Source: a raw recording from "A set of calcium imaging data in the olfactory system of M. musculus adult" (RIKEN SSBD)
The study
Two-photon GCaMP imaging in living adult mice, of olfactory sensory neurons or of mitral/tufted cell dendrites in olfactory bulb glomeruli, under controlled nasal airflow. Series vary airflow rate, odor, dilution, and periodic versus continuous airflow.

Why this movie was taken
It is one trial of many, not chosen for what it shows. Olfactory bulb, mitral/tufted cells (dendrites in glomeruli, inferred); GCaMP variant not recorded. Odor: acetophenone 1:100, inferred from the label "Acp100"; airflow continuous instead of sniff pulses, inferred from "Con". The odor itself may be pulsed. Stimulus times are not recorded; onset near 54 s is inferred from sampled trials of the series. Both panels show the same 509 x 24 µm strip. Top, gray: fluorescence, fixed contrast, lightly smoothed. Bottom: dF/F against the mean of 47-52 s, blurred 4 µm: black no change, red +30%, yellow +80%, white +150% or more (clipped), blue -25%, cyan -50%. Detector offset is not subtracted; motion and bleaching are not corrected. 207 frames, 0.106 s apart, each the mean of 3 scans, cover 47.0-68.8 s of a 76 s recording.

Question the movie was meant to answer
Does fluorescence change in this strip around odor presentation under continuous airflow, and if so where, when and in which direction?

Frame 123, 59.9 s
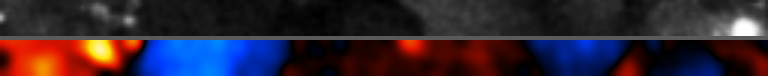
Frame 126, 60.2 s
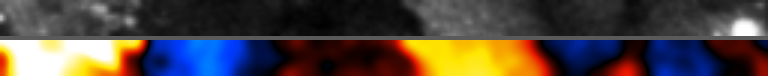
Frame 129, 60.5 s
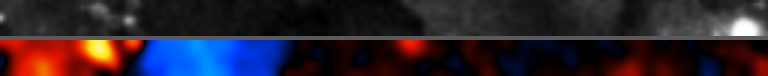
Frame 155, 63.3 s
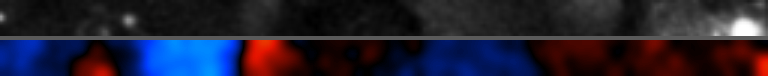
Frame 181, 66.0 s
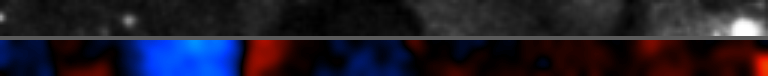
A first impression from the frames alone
A fading responder rebounds slowly, without bursts, after the odor rhythm stops. Frames show the strip's bursts shrinking from about +100% to +6%, a dip to -20% at 60.5 s, recovery by 61.0 s, then a rise to about +40% held from 63.5 to 64.7 s and a decay over several seconds. The sharp border with the suppressed neighbour persists. The rise takes over 2 s, far slower than any burst. Release from inhibition, post-inhibitory rebound, recovery of axons from block, or residual odor falling back into this receptor's working range could explain it (inference). The last idea is testable: an axon silenced by excess odor would fire again as concentration falls.

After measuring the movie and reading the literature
A silenced smell unit glows again after odor
In one recording from a mouse's smell center, one small spot answered each pulse of an odor more weakly until it fell silent, then about a second after the pulses ended it slowly brightened as a smooth wave lasting several seconds, while no other patch in view did so.

What cannot be tested comes first: there is one trial, with no stimulus or airflow record, no blank and no axon imaging. The cause of the event is therefore open.

What is seen is clear. One patch of olfactory bulb, about 17 um wide in this strip, flashes ten times with odor pulses at about 1.64 Hz. Its flashes shrink from about +100% to +6% and the level between them sinks to -20%. Two other responders keep flashing, so stimulation had not stopped. After the last pulse the patch crosses baseline near 61 s, rises smoothly to +36 to +38% around 64 s, halves by 66.0 s and is close to baseline by 68.8 s. Pre-odor means of the same duration never exceed +3%. All three row-thirds show it, and a scan of the whole strip finds no second such hump. The remaining ripple is no larger than before odor. Landmark shifts are far too small to explain it, though they correlate weakly with it. The first reader's description holds.

I lean, at about 35%, to recovery from adaptation or block while a little odor remains. Several measurements go against it. Only 1 of 3 fading regions rebounds; the neighbour that faded most stays at -36% and ends at -29%. The first response of the strip is not earlier than that of its neighbour or the left responder within the frame interval. Its lead later in each cycle could come from shorter, adapting bursts. The steady responders show no residual excitation. A rebound after inhibition is nearly as likely; two right-hand areas that were suppressed during odor end 4-6% above baseline, weakly in its favour, but the most suppressed area does not rebound. Airflow changes, a second odor or a spontaneous event remain possible.

Averaging, blurring and the fixed baseline cannot readily produce a local rise and fall of this size. The excerpt, however, ends at 68.8 s of a 76 s recording and hides the neighbour's later course.

The nearest opened paper, PMC3578271, reports OFF responses and rebound firing in juxtaglomerular cells; PMC6768483 reports post-odor glomerular responses due to flow. What is left as new is the sequence in one patch: fading rhythmic excitation, a dip, then a slow unpatterned rise. My search was small, the source paper was not available, and a remembered afterimage paper could not be checked. I score it as a new case of a known kind, seen once.

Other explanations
1. Circuit or intrinsic rebound after inhibition: about 30%. For: the strip is below baseline just before; rebound firing is published for juxtaglomerular cells (PMC3578271). Against: slow rise of 2-3 s; the most suppressed area does not rebound. Two right-hand areas suppressed during odor end slightly above baseline (+0.04 and +0.06 at 63-65 s), without a comparable hump; these weak overshoots are mildly for it.
2. Airflow, pressure or valve change: about 10%. For: such post-odor glomerular responses are published (PMC6768483). Against: about 1 s delay and one place only. No flow record.
3. A second stimulus ("Gua-Acp" may name two odors): about 10%. No record excludes it; the slow onset is against it.
4. Spontaneous slow event: about 10%. One trial cannot exclude it; none in the 7 s before odor.
5. Motion, focus or processing: about 5%. Landmark x, y and brightness do correlate with the strip after 61 s (0.43, 0.44, 0.38), but from rebound to end the spot moves only 0.03 px in x and 0.10 px in y and changes 2% in brightness, too little for a 36% change filling all rows.

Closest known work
Nearest opened: PMC3578271 (passages). Same: post-odor (OFF) rises, and rebound firing in 4 of 7 inhibited juxtaglomerular neurons. Differs: single cells around glomeruli. What is left as new: in one patch, rhythmic excitation that fades below baseline, followed by a slow unpatterned rise about 1-5 s after the last burst.
PMC6768483 (passages): post-odor glomerular responses explained by flow and pressure; no fading-then-rebound sequence seen.
PMC6397952 (passages): mitral/tufted cells signalling concentration decrements; fast spikes.
PMC8059884 (passages): adapting, suppressive and slowly decaying glutamate input, with mitral/tufted suppression mostly mirrored there; supports an input origin, no such rebound in passages read.
PMC7198493 (passages): depolarization silences OMP-mutant olfactory neurons; a mechanism lead only.
PMC11908152 (passages): non-monotonic mitral/tufted glomeruli, explained by inhibition.
PMC3610170 (passages): offset responses from sniff bursts in awake mice.
PMC4672005 (passages): adaptation; no rebound in passages read.
PMC9352350 (passages): acetophenone-sensitive glomeruli; no rebound in passages read.
PMC4219419 (searched inside): no match for offset or rebound.
PMC4585128 (abstract only): habituation by reduced peripheral input.
Patterson et al. on odor afterimage (memory; not retrieved): possible strong precedent, untested.

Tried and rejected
Onset latency as a test of sensitivity: no difference within frame resolution between strip, neighbour and left responder; came out against the preferred reading.
Other regions: column scan finds no second hump.
Map match explained by baseline brightness: rejected across the border (partial r 0.97), not rejected inside the strip.
Motion: see rivals; too small.
Burst rhythm in rebound: only baseline-sized ripple, while the same analysis finds the odor bursts.
Order of recovery: earlier argument dropped, since the neighbour's later rebound was not seen.
Processing: averaging 3 scans into 0.106 s frames and a 4 um blur cannot create a 3 s rise or a fixed 17 um patch. The baseline is one fixed 47-52 s mean, so a gradual change in brightness could enter dF/F, but the rise returns to near zero by 68.8 s. The excerpt ends there, though the recording runs to 76 s, so the neighbour's later course is hidden. The undisplayed detector offset makes all percentages approximate; the gray panel's are inflated by black level. A focus change cannot be fully excluded in one plane.
"Continuous airflow": rhythm during odor and a weak one before it leave this label uncertain ("Con" may mean control or concentration).

